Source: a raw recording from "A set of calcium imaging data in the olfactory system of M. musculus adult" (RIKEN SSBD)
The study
In vivo two-photon calcium imaging of the adult mouse olfactory system (sensory neuron cell bodies, their axon terminals in olfactory bulb glomeruli, and mitral/tufted cells), comparing activity during nasal airflow and during odors at several dilutions.

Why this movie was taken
It is one of repeated trials on field anterior1 at airflow rates of 50, 100, 200 and 300 (probably mL/min); this is rate 50, trial 2. GCaMP (variant not recorded) in olfactory sensory neuron axon terminals in glomeruli reports calcium. Both panels show the same 509 x 509 µm field, 1.99 µm per pixel. Left: fluorescence in gray, fixed contrast, lightly smoothed. Right: dF/F against the mean of 0-9 s, 4 µm blur: black no change, red +12%, yellow +32%, white +60% or more, blue -10%, cyan -20%. There are 104 frames, 0.429 s apart, 3-frame running mean, 0.0 to 44.2 s of a 45 s recording. Airflow times are not recorded; onset near 13 s is only inferred from sampled trials of the series, and no end time is given. There is no motion or bleaching correction, and detector offset is not subtracted. Single sniffs cannot be resolved; fast flicker or banding may be aliasing.

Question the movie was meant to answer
Does calcium in these glomerular terminals change with nasal airflow at this rate, and if so, where and when?

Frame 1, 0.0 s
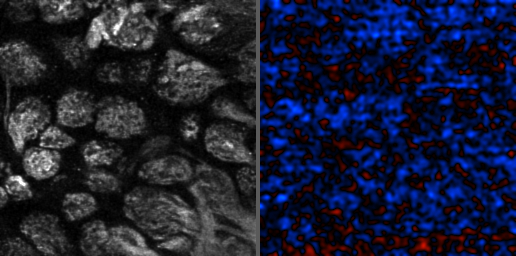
The field is the glomerular layer of the olfactory bulb, where sensory neuron axons from the nose end. In mice, axons from neurons expressing the same odorant receptor generally converge on the same few glomeruli, so each rounded island of GCaMP-filled neuropil probably represents one receptor type. The dark gaps between them probably hold unlabelled periglomerular cells and vessels. Streaming fibres in one corner look like axon bundles of the olfactory nerve layer entering or skirting glomeruli.

When spikes reach these terminals, voltage-gated calcium channels open, and the calcium drives glutamate release onto mitral, tufted and periglomerular cells. Many sensory neurons are known to respond to air pressure as well as odorants, through the same cAMP cascade, so airflow alone could raise calcium in some glomeruli. This weak-flow trial tests that.

For now the terminals appear to be at baseline. Glomeruli differ in resting brightness, which may reflect axon density, GCaMP level, depth or resting calcium, and does not by itself show activity. The dF/F map is a fine mottle, slightly below the reference mean overall, that crosses glomerular borders and gaps alike. No glomerulus stands out as a unit; the faint horizontal banding may be aliasing and cannot be read as sniffing.

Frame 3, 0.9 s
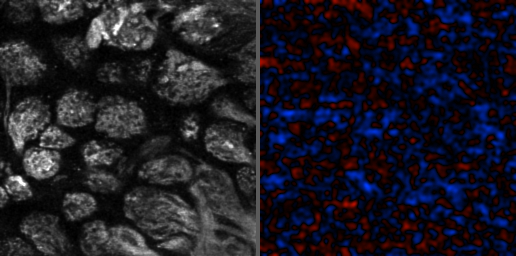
The sensory terminals stay at rest: over this second no glomerulus raises or lowers its calcium as a unit. The slight field-wide deficit seen at the start shrinks from about -2% to within 1% of the reference, but the shift runs through glomeruli, fibre bundles and dark gaps in similar proportion. Calcium entering one receptor type's terminals should instead fill that glomerulus and stop at its edge. A small change in focus or detection is therefore a more likely cause than spiking, although weak activity shared by many glomeruli cannot be excluded.

Quiet here does not mean silent. In other work, isolated olfactory sensory neurons fire endogenously at 0-10 Hz, at rates that depend on their receptor type [PMC13116878]. Such unsynchronised spikes, spread over the many axons of a glomerulus, would probably average into its resting fluorescence, which these frames cannot separate from noise.

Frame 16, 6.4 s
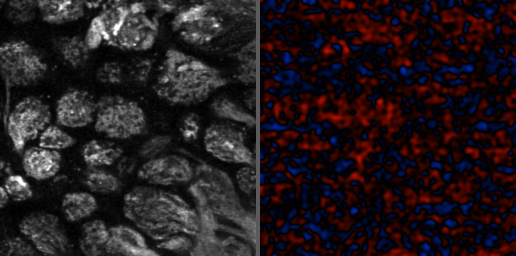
The sensory terminals remain at rest. The dF/F map shifts from slightly below the reference mean to about 1% above it by 3.4-5.6 s, then breaks into weak mixed bands by 6.4 s. The shift is small and crosses glomeruli, axon bundles and dark gaps in similar proportion, whereas receptor-specific input should raise whole glomeruli and leave their neighbours unchanged. At 6.4 s a positive band covers a row of neighbouring glomeruli, but it also spans the gaps between them and was not there as a stable patch before, so it is not a convincing response.

Slow depth movement, blood-volume changes or laser drift probably cause the wander; a faint shared rise in terminal calcium cannot be excluded. In other work, GABA spilling over from periglomerular cells tonically activates GABA-B receptors on these terminals and restrains their N-type calcium channels [PMC13223235], which may help keep spontaneous spikes inconspicuous.

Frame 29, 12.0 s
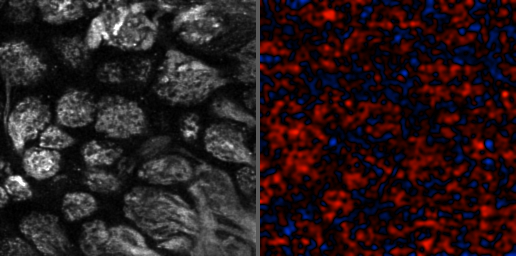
The sensory terminals still show no clear response, though some may be gaining a little calcium. First the signal dips about 1.5% across glomeruli, axon bundles and gaps alike near 8.2-8.6 s, then recovers through 10.3 s and stands about 1.4% above the reference at 11.2-12.0 s. As before, so broad a swing fits a depth, brightness or blood-volume change better than receptor-specific spiking.

On top of it, one small glomerulus below the left-hand cluster averages only about 4% at 11.2 and 12.0 s, with local spots near 8%, and a fainter hint at 9.4 s. The cluster is raised by a similar amount, and its round glomerulus reaches about 5%. These excesses are only two or three times the resting fluctuation of a glomerulus. If they are real, axons sharing a receptor may be firing together and loading their terminals with calcium, either spontaneously or with breathing, since they precede the inferred airflow onset. Persistence within glomerular borders would decide it.

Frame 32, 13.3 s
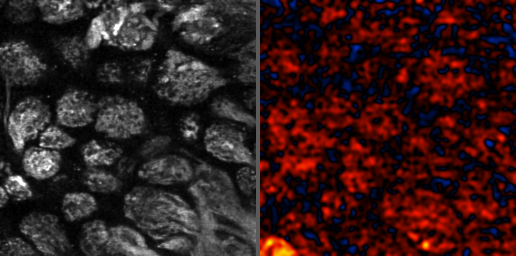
Sensory terminals in one dim glomerulus at the corner of the field abruptly load with calcium, the first convincing response of this trial. They are at baseline through 12.9 s, then at 13.3 s average about 18%, with parts near 30%, while the neighbouring gap stays low. Many axons sharing a receptor are probably firing almost together and opening their presynaptic calcium channels. The running mean blurs the exact onset and may dilute this first rise.

Other terminals rise more weakly, against a field average of under 3%: the large fibrous glomerulus averages nearly 6%, the left-hand cluster about 6-7%, and the triangular glomerulus only 4-5%, which is hardly above its surroundings. The timing fits the inferred airflow onset, and unequal receptor-dependent sensitivity could explain the ranking; in other work, about half of all glomeruli respond to airflow, with amplitudes that vary from one to the next [PMC13116878]. Airborne odour or a sniff change remains possible.

The earlier small-glomerulus patch persists near 4% without growing, so a separate, weak early signal remains uncertain.

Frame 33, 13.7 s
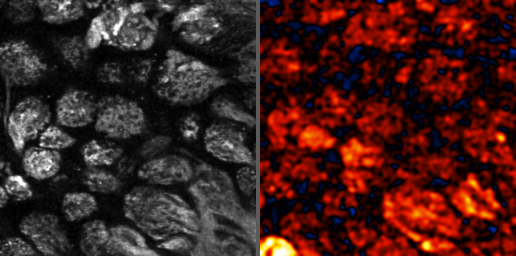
The airflow-period response now spreads to several receptor maps at once, with sensory terminals in separate glomeruli loading calcium while their neighbours stay nearer baseline. The corner glomerulus climbs from about 18% to 40% on average, with its core past 60%. The large fibrous glomerulus reaches about 10%, as does the upper part of the fibre-rich tissue beside it, with a low gap between them, and a compact oval structure below the fibrous glomerulus reaches about 16%. Two small glomeruli left of centre also light up within their outlines, to about 15%. The triangular glomerulus hardly changes, so its weak rise remains uncertain.

Such a patchwork argues against drift and fits near-simultaneous firing in some receptor populations but not others, probably through unequal sensitivity to airflow, though trace odour could do the same. The running mean stretches a step over about three frames, so the corner glomerulus may only look earlier because its signal is largest. Streaks in the fibre-rich region could be spiking axons as well as terminals.

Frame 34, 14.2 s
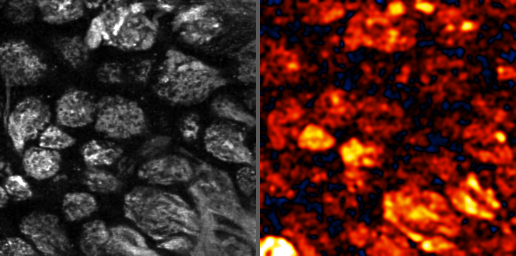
The same receptor populations keep loading their terminals with calcium, and further ones join. The corner glomerulus now exceeds 60% over most of its visible part. The two small glomeruli left of centre reach about 25% and the large fibrous one about 15%, with its brightest strands near 30%. The compact oval structure below it reaches about 24%. Gaps stay near baseline, and the triangular glomerulus lags behind the field average, so its earlier weak rise looks less like a response. The convoluted glomerulus near the upper edge now also rises, to about 12%.

Continued firing probably adds calcium faster than terminals clear it, though GCaMP's lag and the three-frame mean could stretch an abrupt rise into these same frames.

The fibre-rich tissue strengthens as separate streaks, reaching about 40%, with quiet strips between. Responsive axons may run there beside unresponsive ones, as in the nerve layer, where axons of different receptor types intermingle. Compact spots also brighten at the upper edge and within one right-hand glomerulus. They may be small axon bundles or cut edges of other glomeruli, and need to persist to count as responses.

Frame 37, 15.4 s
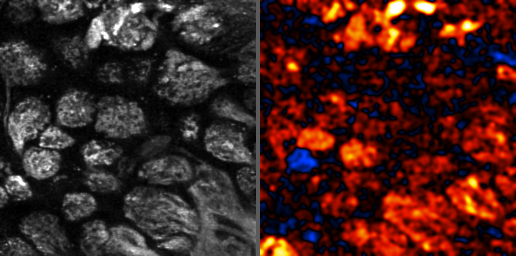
The sensory terminals now diverge in both direction and timing. The corner glomerulus, the two small ones left of centre, the large fibrous one and the oval structure below it peak around 14.2-14.6 s and weaken by 15.4 s: the corner from about 50% to 26%, the small pair from nearly 30% to about 17%. Their firing has probably slowed so that calcium clearance outpaces entry, through receptor adaptation or presynaptic GABA-B inhibition, though the airflow may also have changed.

At the upper edge, two compact structures instead keep climbing, from about 30% to 55%, with cores above 60%. Their persistence shows that they are real responses, probably of more slowly recruited axons. The convoluted glomerulus beneath them peaks late as well, at about 15-17%.

One round glomerulus touching the left small responder drops below rest. It stood about 5-7% above the reference at 12.9-13.3 s, is back at zero by 14.6 s, and falls to about -6% over most of its outline by 15.4 s while its neighbour stays raised, which argues against a field-wide focus shift. Its terminals probably had spontaneous calcium entry to lose, through receptor suppression or lateral presynaptic inhibition.

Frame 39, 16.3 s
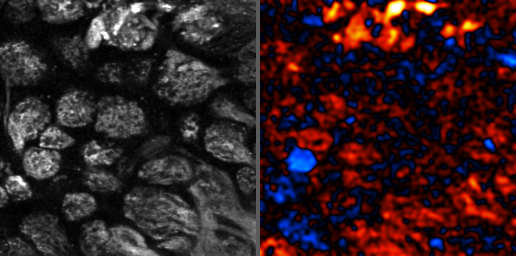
The early-responding sensory terminals keep clearing calcium while suppression deepens and widens. Over about a second, the two small glomeruli left of centre fall from about 17% to 7%, the large fibrous one from 10% to 5%, and the corner glomerulus from 26% to 9%. Their spike input has probably dropped, leaving pumps and exchangers to restore resting calcium. The upper-edge structures stay near 50%, so the decline is not shared by all inputs.

The round glomerulus sinks to about -10%, with its core near -14%, beside a neighbour still above rest; loss of ongoing calcium entry fits better than focus drift. Two glomeruli nearer the corner now dip patchily, by 3-4% on average, although the field as a whole is still above the reference. The oval structure below the fibrous glomerulus reverses from about 11% above rest to several per cent below it, so input that had excited it is followed by an undershoot, and a bright strip in the right-hand glomerulus drops too.

In other work, presynaptic GABA-B inhibition acts mostly within a glomerulus [PMC7335155]. That could contribute to an undershoot in terminals that were excited, but makes suppressed firing in the nose the more plausible cause for the round one.

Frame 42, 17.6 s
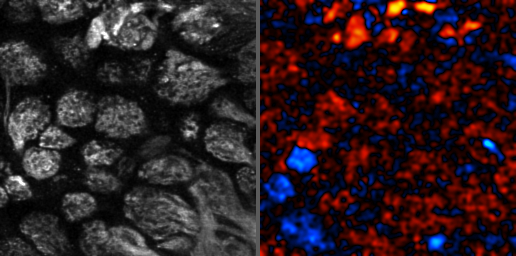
Terminal suppression now outlasts the early activation. The round glomerulus holds at about -10%, deepest in its upper part, as if its terminals had settled at a lower calcium level with less ongoing spike-driven entry. The small bright glomerulus below and to its left fills in from a patchy dip to about -7%, and the larger one near the corner deepens to about -5%, though unevenly. All three sink while the field average stays above rest, so darkening of the whole field does not explain them. Sustained receptor suppression in the nose or presynaptic inhibition in the bulb remain possible.

The corner and large fibrous glomeruli return almost to rest, while the left small responder stays near 7%. The slower upper-edge structures now decline too, from about 50% to 27%, probably as their firing weakens.

Two compact structures also sit well below rest: a bright strip in the right-hand glomerulus at about -16% and the oval structure below the large fibrous one at about -10%. Both had risen at 14.2-14.6 s, so they probably report input that first increased and then fell below its resting level. Sideways tissue drift is far too small to cause this, though a local depth shift is not excluded.

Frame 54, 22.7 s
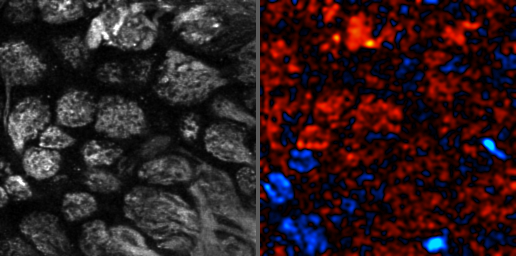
The two phases of the response are separating further: activation in the upper-edge terminals ends, while most suppression persists. The upper-edge structures fall from about 27% to 8-9% by 19.3 s and to rest by about 20.5 s, so their spike input has probably stopped and calcium clearance has caught up. One lobe of the convoluted glomerulus just below them instead holds about 10-12%, suggesting slower-adapting input to part of its terminals.

The round glomerulus stays near -9% until about 19.3 s, then eases to about -4% by 22.7 s, probably as ongoing calcium entry resumes. The small bright glomerulus to its lower left stays at about -8%, its deepest so far, and the larger one near the corner stays near -5%, so recovery is not shared. The oval structure below the large fibrous glomerulus deepens from about -10% to the map's floor at -20%, and the strip in the right-hand glomerulus does the same. Their growth in place over several seconds fits a sustained loss of resting input better than brief movement, though slow change in depth remains possible.

The left small responder remains near 7%. Two neighbouring round glomeruli reach 5-6% at 22.7 s, too recently to call a response.

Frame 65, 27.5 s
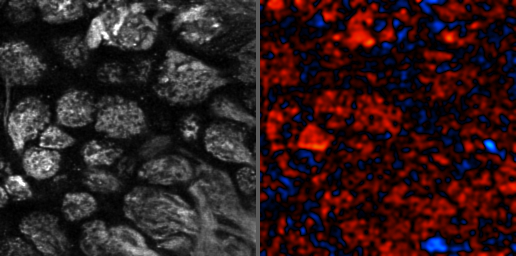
The suppressed terminals now recover, each receptor population on its own schedule. The round glomerulus breaks into a partial ring by 24.5 s and is at rest by 24.9-25.7 s. The larger one near the corner fades more gradually, while the small bright glomerulus still averages about -5% at 25.7 s, with parts near -10%, and is close to rest only by 27.5 s. Spontaneous firing and its calcium entry are probably returning as receptor suppression or presynaptic inhibition lifts; without a recorded end to the airflow, I cannot call this an off-response.

The left small responder stays raised at about 7-10%, so its terminals may still receive extra input while its neighbour recovers. Because it may have been raised before airflow, slow drift could contribute. The two round glomeruli above it keep a weak elevation of about 5-6%, making a small sustained response more plausible.

The compact dips below the large fibrous glomerulus and in the right-hand one shrink from about -20% toward -12 to -15% by 27.5 s, outlasting the others. Their slow return also looks like resting input being restored, though a local depth change remains possible.

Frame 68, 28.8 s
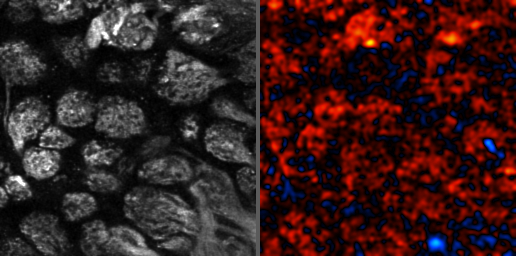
Most sensory terminals are back near rest, and the elevation of the left small responder weakens. It holds near 10% across its outline until 27.9 s, then thins to a patchy 7% by 28.8 s. Its extra calcium entry has probably lessened, but part of the drop could be a depth change: its lower border fades most, while the two round glomeruli above it stay raised mainly along their upper borders. That leaves my suggestion that those two respond uncertain.

The patch in the convoluted upper glomerulus strengthens slightly instead, its lobe averaging about 11% with one spot near 35%. Some of its axons may keep firing, though the field average also rises a little, so a shared brightness change could contribute.

The formerly suppressed round glomerulus and the one near the corner stay at or above rest, so their recovery holds; the small bright one is weakly patchy around rest. The two compact dips persist at about -10 to -12%, so resting input there has probably not fully returned.

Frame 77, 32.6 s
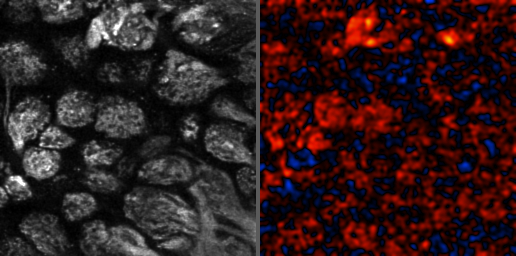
Weak calcium elevations persist in a few terminal populations while the last compact dips fade. The two round glomeruli above the left small responder carry about 5-7% across much of their outlines, clearest from 30.9 s, with low gaps around them. That filled pattern favours a small sustained input over the upper-border shift I suspected at 28.8 s, although the field average is itself about 2% above rest and slow drift could contribute. The left small responder also holds near 7%, so its fading then was not the end of its elevation.

One lobe of the convoluted upper glomerulus keeps about 10%, with spots near 25%, and a compact spot in the glomerulus to its right reaches nearly 30%. Some axons there may still be firing, or a depth change may have brought bright fibres into view.

The dips below the large fibrous glomerulus and in the right-hand one weaken markedly by 30.0-30.9 s, to within a few per cent of rest. The upper part of the round glomerulus slips slightly below rest from 31.8 s; so small and partial a change is not firm evidence of renewed suppression.

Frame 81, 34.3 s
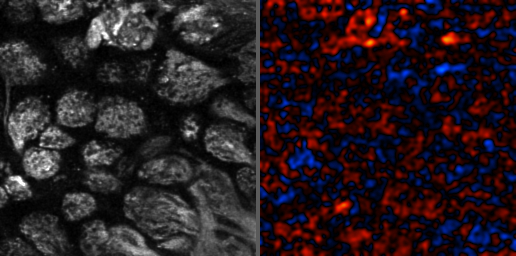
The weak elevation shared by the left-hand cluster drops out for now, and the drop looks more collective than receptor-specific. The two round glomeruli above the left small responder still stand a few per cent above rest at 33.0 s, thin at 33.5-33.9 s and are down to about 2% by 34.3 s. The left small responder and the glomerulus beside it fade with them, and the field average falls from about 2% to 1%. Spike input to several receptor populations could have dipped together, but a depth, brightness or blood-volume change is at least as likely, which weakens the sustained input I favoured at 32.6 s.

The formerly suppressed round glomerulus is back at rest at 33.5 s, then slips to about -3%, with parts near -7%. Because this rides on the field-wide fall, renewed suppression remains unproven.

The convoluted upper glomerulus shrinks toward a partial rim, while its lower-edge spot and the one in its right-hand neighbour stay near 25%. Some axons there may still be firing, though bright fibres brought into the imaging plane by a small depth change would look the same.

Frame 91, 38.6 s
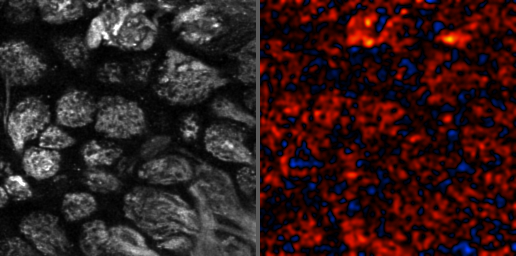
The sensory terminals show no new receptor-specific response; weak elevations come and go around rest. The left small responder refills to about 5-7% across its outline by 35.2-36.5 s, then thins to about 4% by 37.8-38.6 s. The two round glomeruli above it are patchily near 5% by the end. Low-rate firing could come and go in these axons, but the field average also drifts from about 1% to 2.4%, so a shared depth, brightness or blood-volume effect is at least as likely.

The formerly suppressed round glomerulus stays slightly low in its upper-middle part, and by 38.6 s only a narrow band is left beside a faintly raised margin. The spot in the convoluted glomerulus's right-hand neighbour is likewise paired with a dip just above it at 37.8 s. Such pairs suggest slightly moved tissue, probably in depth or only locally, rather than renewed suppression or firing. One lobe of the convoluted glomerulus keeps about 8%, with a spot near 25%, so some residual calcium entry there remains possible.

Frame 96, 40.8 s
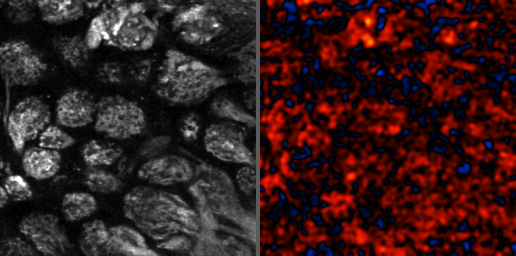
The sensory terminals stay near rest, with one weak glomerular elevation now taking shape. The small round glomerulus below the left-hand cluster is raised only along its upper border at 39.1 s, then fills most of its outline to about 6-7%, with parts near 11%, by 40.3-40.8 s. Renewed low-rate firing in one receptor population could do this. But the field average, now about 2.5% above rest, drifts upward too, and a similar weak patch near 11-12 s preceded the inferred airflow, so it cannot be tied to flow.

The left small responder refills slightly from 39.5 s, while the residual dip in the formerly suppressed round glomerulus shrinks to fragments. The small bright glomerulus beside it, also once suppressed, is now about 5% above rest; rebound firing is possible, but shared drift is at least as likely.

The spot to the right of the convoluted glomerulus weakens from nearly 30% to about 20%. The convoluted glomerulus keeps a lobe near 8% with a spot above 25%, so residual calcium entry and bright fibres moved in depth remain indistinguishable there.

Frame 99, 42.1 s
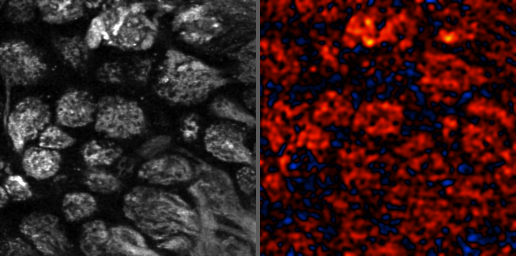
Fluorescence in many glomeruli drifts up together, a weak shared rise rather than a new receptor-specific response. The large central glomerulus, the triangular one and the right-hand one fill in gradually to about 4-7% by 41.6-42.1 s, with local patches near 10%, and the upper right member of the left-hand cluster joins them. The gaps between change little in the dF/F map, but uncorrected detector offset mutes them there; in the fluorescence itself, dim tissue gains nearly the same fraction as bright neuropil. A small focus or brightness change is therefore more likely than a common increase in low-rate spiking, although the latter, perhaps with breathing, cannot be excluded. The formerly suppressed round glomerulus does not join in yet and remains patchy around rest, so a uniform gain change alone is a poor fit.

The small round glomerulus below the cluster thins back to fragments, so its filling at 40.8 s was transient. The convoluted glomerulus stays raised and its right-hand neighbour's spot returns to nearly 30%, making that spot's earlier weakening a fluctuation; firing and fibres moved in depth remain indistinguishable there.

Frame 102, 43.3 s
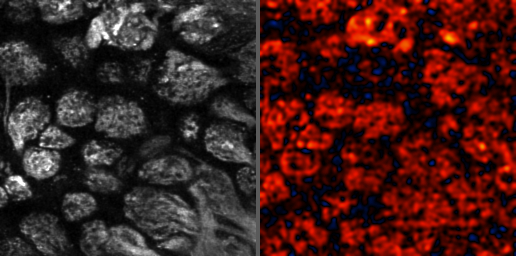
The weak shared rise now reaches terminals that were suppressed during the airflow period. The round glomerulus starts near rest except along its left rim, then the elevation extends around its lower edge by 42.9 s and forms an almost complete ring, with a partly filled centre, averaging about 6% by 43.3 s. The small bright glomerulus beside it fills to about 8%. My 42.1 s argument against a common gain change, that the round glomerulus stayed out, is therefore weaker.

Returning low-rate firing or rebound could load these terminals, but receptor-specific input would more likely fill the whole outline. A rim raised on every side fits a small depth shift that widens the optical section through the glomerulus better than sideways displacement.

The central, triangular and right-hand glomeruli stand near 6-8%. Gaps look close to rest in the dF/F map, but their fluorescence rises in nearly the same proportion, which again points to a shared optical cause. The convoluted glomerulus and its neighbour's spot also persist, without resolving whether those axons are firing.

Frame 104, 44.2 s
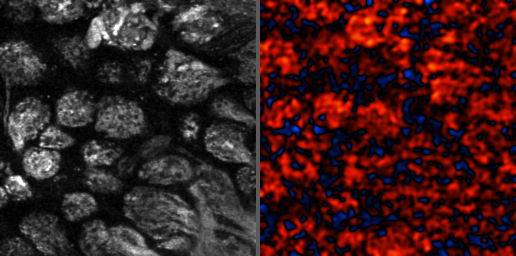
The weak shared rise persists to the end of the trial, still without a firm sign of receptor-specific rebound firing. The once-suppressed round glomerulus keeps a thinning, more broken ring, yet still averages about 5%, and the field average has slipped only slightly, to 3.4%. The left small responder thins to about 4%, with a dip along its upper border, and the spot beside the convoluted glomerulus weakens to below 20%. Calcium could clear this quickly if firing slowed there, but small opposite changes in neighbouring places fit a slight tissue movement or noise better. The final map is noisier, perhaps because fewer frames are averaged at the recording's end.

The triangular and central glomeruli stay near 7% and the upper right left-cluster glomerulus near 9%, and the convoluted one keeps a lobe near 10%, so weak firing or, more likely, shared drift persists there.

Overall, the convincing responses remain the receptor-specific activations from about 13 s and the slower suppression of the round glomerulus and a few other structures. Without recorded airflow times, their link to flow remains inferred.

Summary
Sensory neuron axons sharing an odorant receptor generally converge on the same few glomeruli. When they fire, calcium enters their terminals and triggers transmitter release onto bulb neurons, so GCaMP there reports each receptor population's input. Until 12.9 s the terminals stayed near rest, apart from field-wide wander and doubtful elevations of about 5% from 11 s.

At 13.3 s the corner glomerulus rose to about 18%, then to 50% by 14.2 s, with much of it above 60%. Two small glomeruli left of centre reached nearly 30%, the large fibrous one about 15%, and streaks in the fibre-rich tissue beside it about 40%, while gaps and some neighbours stayed low. These peaked near 14.2-14.6 s and mostly faded by 17.6 s; two upper-edge structures climbed later to about 55%, and were at rest by about 20.5 s.

One round glomerulus instead fell to about -10% by 16.3 s, held until about 19 s, and was at rest by 25 s. Two others dipped less and recovered later. An oval structure below the fibrous glomerulus rose to 24%, then fell past -20%. Weak later changes, including the shared rise after 41 s, cannot be separated from drift.

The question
Yes for where and when; the airflow link is strong but still inferred. Terminal calcium changes in selected glomeruli and in both directions: activation of the corner glomerulus, the small pair, the fibrous glomerulus and its fibres at 13.3-14.6 s; the upper-edge structures from 13.7 s, peaking near 15.4 s; suppression of the round glomerulus from about 15 s. Sharp borders and opposite signs in neighbours rule out simple drift, and sideways tissue drift stayed under about 0.3 µm.

The three other trials at this rate repeat the main pattern: the corner glomerulus rises at 13.3 s in each, and the round one falls to -10% or lower. In one trial at rate 200, the corner glomerulus stays near 35% until about 23 s and then drops, so at rate 50 the terminals probably adapted while air was still flowing. Airflow times are unrecorded, and trace odour in the air stream or a changed sniff could act similarly. One faster trial does not establish rate dependence.

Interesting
1. The round glomerulus drops below rest while the small responder touching it is raised, and it does so in every rate-50 trial. Its terminals probably lost ongoing calcium entry. In other work, GABA-B inhibition of terminals is largely intraglomerular [PMC7335155], which favours suppressed firing in the nose. I am confident of the dip, not its cause. Image sensory neuron somata, and block GABA-B receptors in the bulb.

2. The upper-edge structures keep climbing at 15.4 s as the early responders fall. Their neurons may be recruited later or adapt more slowly, perhaps because of where they sit in the nose. I am confident of the different timing, less so that these are whole glomeruli. Image faster, record sniffing, and trace the axons through depth.

3. The oval structure below the fibrous glomerulus rises, then undershoots for more than 10 s, and repeats this in the other trials. Its input may fall below resting firing after the first burst, or presynaptic inhibition may outlast it. A flow-locked change in depth is not excluded, since different parts of it rise and fall most. Imaging with a calcium-insensitive second marker would separate these.

